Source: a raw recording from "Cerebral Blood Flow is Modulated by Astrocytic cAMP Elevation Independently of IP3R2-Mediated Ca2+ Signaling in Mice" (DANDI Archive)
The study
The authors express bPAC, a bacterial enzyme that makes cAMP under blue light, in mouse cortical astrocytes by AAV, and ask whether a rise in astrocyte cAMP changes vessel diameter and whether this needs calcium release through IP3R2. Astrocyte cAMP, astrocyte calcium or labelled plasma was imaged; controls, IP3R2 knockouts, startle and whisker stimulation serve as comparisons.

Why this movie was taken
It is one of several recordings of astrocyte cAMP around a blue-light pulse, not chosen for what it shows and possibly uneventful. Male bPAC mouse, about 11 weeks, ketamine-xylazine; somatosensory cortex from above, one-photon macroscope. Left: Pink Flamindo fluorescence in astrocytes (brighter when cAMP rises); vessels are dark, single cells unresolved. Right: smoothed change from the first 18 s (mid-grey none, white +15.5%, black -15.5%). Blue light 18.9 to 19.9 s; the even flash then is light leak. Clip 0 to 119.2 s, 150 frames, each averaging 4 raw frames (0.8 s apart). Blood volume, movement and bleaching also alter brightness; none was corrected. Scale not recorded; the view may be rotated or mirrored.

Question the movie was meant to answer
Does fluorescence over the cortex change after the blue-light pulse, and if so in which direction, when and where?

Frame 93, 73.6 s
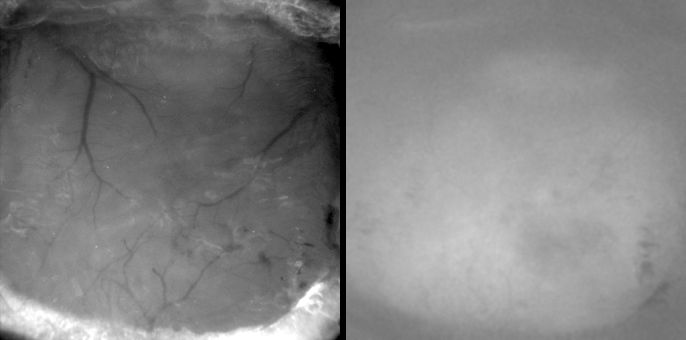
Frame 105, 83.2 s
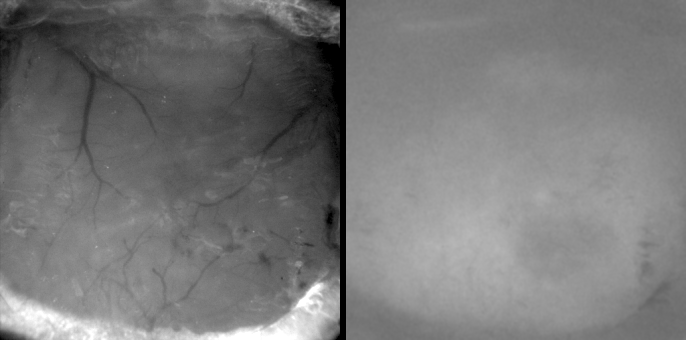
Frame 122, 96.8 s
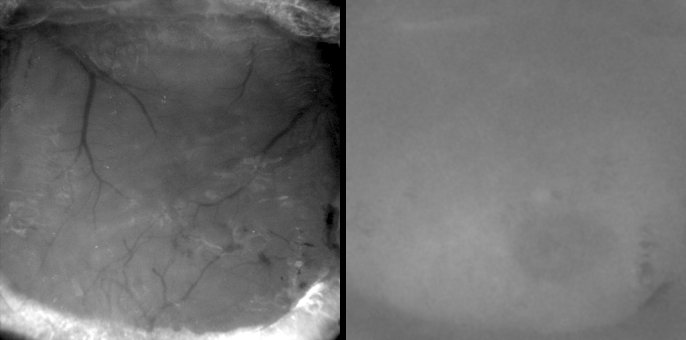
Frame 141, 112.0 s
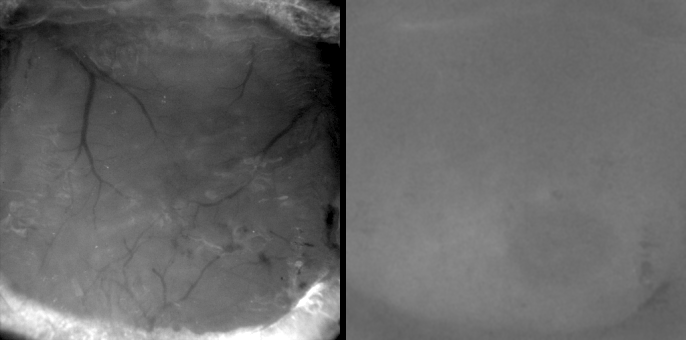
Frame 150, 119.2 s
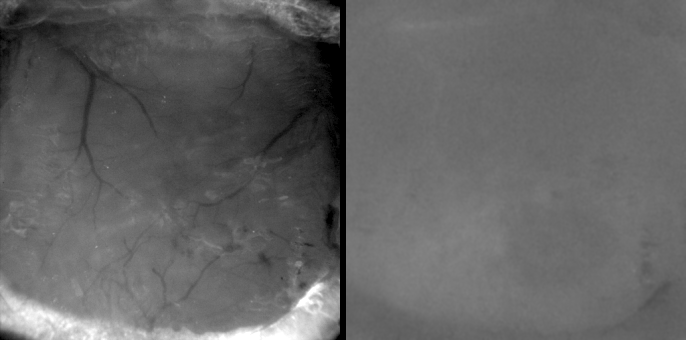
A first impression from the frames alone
A sharply outlined, nearly circular area of the astrocyte sheet loses its cAMP signal sooner than its neighbours. From about 68 s a round dim zone emerges, is outlined on all sides by 83 to 88 s, and remains faintly visible at 119.2 s. It is larger and smoother than the irregular, vessel-marked low area seen there right after the pulse, so the two may be different things. Visible vessels cross it without clear widening. The notes report that it reappears earlier in the same mouse after a weaker pulse, so it follows the stage of recovery. Astrocytes there may clear cAMP faster or have less active bPAC late on. Nothing in the background predicts such an edge. A circle could also be a virus injection site, a field exposed to light earlier, or a local metabolic or blood-filling territory; all of these are guesses.

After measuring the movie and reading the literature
Round cortical patch recovers early from light-driven cAMP
After blue light made astrocytes in one mouse's cortex produce the messenger cAMP, a roundish patch lost its signal about a tenth sooner than its surround in two anaesthetised recordings and, less clearly, in one awake recording; the cause is untested, and a virus injection or small injury there is the likeliest guess.

The first reader saw a real thing, in one mouse. After a 1 s blue pulse nearly the whole cortex brightens, and during recovery a slightly oval patch, about 100 by 85 pixels, goes dim before its surround. All four flanks reach half-recovery 5-7 s later than the core's 54 s. It is not simply a weak area: pixels matched for peak still differ, and across the outline half-time steps while mean peak hardly changes. Among 1021 disc positions and sizes the best closed low is here, and nothing similar lies elsewhere in the view.

With a 200 ms pulse the same outline appears, 4 of 4 flanks later by 3-5.5 s, but the top flank nearly catches up late (1.3 s). In the awake movie the zone sits at the same tissue position, yet movement makes it noisy and at 80% of peak the right flank does not lag. The control mouse lacks it, and neither of two other bPAC mice has a comparable disc; one has a smaller, weaker closed low late on (1.9 s). So: three recordings, one clear zone, one animal of three with bPAC.

Averaging and display did not make it: the fluorescence panel gives the same leads as the smoothed change map, and bleach correction barely matters. Four-frame averaging (0.8 s) is finer than the lead. The excerpt stops before full recovery, so late levels are incomplete. One-photon projection mixes depths and blurs the edge; overlying blood could contribute.

The cause is not shown. In the awake movie a bright irregular patch lies inside the outline, and in the anaesthetised one there are dark marks and bright streaks. An injection core or small injury is my leading guess, but median resting brightness there is ordinary in both anaesthetised movies, and coordinates and histology are missing. Gliosis near cortical AAV injections is known (PMC10944330), without cAMP.

Nor is the mechanism. After 1 s the core's recovery looks like a uniformly faster clock in 4 of 4 flanks, as faster clearance predicts. After 200 ms a constant lead fits better in 3 of 4, as less starting cAMP with a saturated sensor predicts. The lead mostly grows with dose, but less than faster clearance predicts. Large-vessel contrast shows no local change; capillary blood volume is untested.

The source paper could not be found, so whether it plots this is unknown; the record does not mention it. What remains new is narrow: in this mouse, recovery time rather than peak reveals a bounded patch.

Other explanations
1. Less bPAC or less blue light, with sensor near saturation hiding it at the peak (35% as mechanism). For: constant lead after 200 ms in 3 of 4 flanks. Against: lead grows through recovery after 1 s in 4 of 4; the light-pulse frame is not dimmer in the core (+20.1% against +19.3%), but that frame mixes leak and response.
2. Local blood volume (15%). For: a 1-1.5% deficit is within what haemoglobin could give; no reflectance. Against: vessel/tissue contrast drifts alike in the zone (0.9391 to 0.9457) and to its left (0.9567 to 0.9617); the deficit ends with the 200 ms response. Capillaries untested.
3. Optical or illumination mark (2%). Against: absent at baseline and in the control, moves with the tissue.
4. Bleaching (2%). Against: core and flanks end the 200 ms movie within about 0.1%; robust to slope.
5. Cortical functional module (10% as origin). For: blotchy late recovery in 2 of 2 other bPAC mice. Against: no comparable disc there; no area map.
6. Earlier light exposure or imaging field (5%): not testable.
7. Only contrast with a long-lasting left region: against, 4 of 4 flanks are later at 50% in both anaesthetised movies, though the top flank nearly converges late after 200 ms (1.3 s at 20%).

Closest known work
Nearest opened: PMC10944330 (passages): AAV8 in mouse cortex raises GFAP near injection sites in proportion to transgene expression. Same: focal astrocyte change around cortical injections. Differs: neuronal promoter, no cAMP. Left as new: only the observation that a bounded patch can be told apart by recovery time at equal peak, in one mouse.
PMC5544736 (opened, passages): Pink Flamindo AAV under GFAP promoter, injected focally in mouse S1; in HeLa with bPAC, amplitude and duration depend on light duration. No bPAC in brain, no recovery map.
PMC6981284 (opened, passages): Pink Flamindo in vivo with noradrenaline; heterogeneity between cells not explained by basal sensor intensity. No bPAC, no early-decay territory.
PMC10487464 (opened, passages): macroscope, thinned skull, blue LED, astrocyte Gq and blood flow. No cAMP.
PMC4945151 (abstract only): astrocyte processes respect barrel borders; bears on the module reading.
PMC12554215 (abstract only): photoactivated cyclase in cortical astrocytes; abstract mentions synaptic effects, not cAMP decay.

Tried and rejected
- Peak amplitude as cause: rejected by amplitude-matched pixels, 2 movies.
- Optical mark: rejected by registration. Bleaching: rejected by slope changes and common end level.
- Display processing: rejected; the left panel gives the same leads as the right in both movies tested.
- Chance disc: rejected by the position scan; an earlier, finer combined run printed nothing.
- My earlier claim that faster clearance is favoured: withdrawn, since shift and scale tests disagree between doses.
- Resting-brightness test of an injection core: negative in 2 of 2 anaesthetised movies, positive in 1 of 1 awake.
- Slope at equal level: too noisy, dropped.

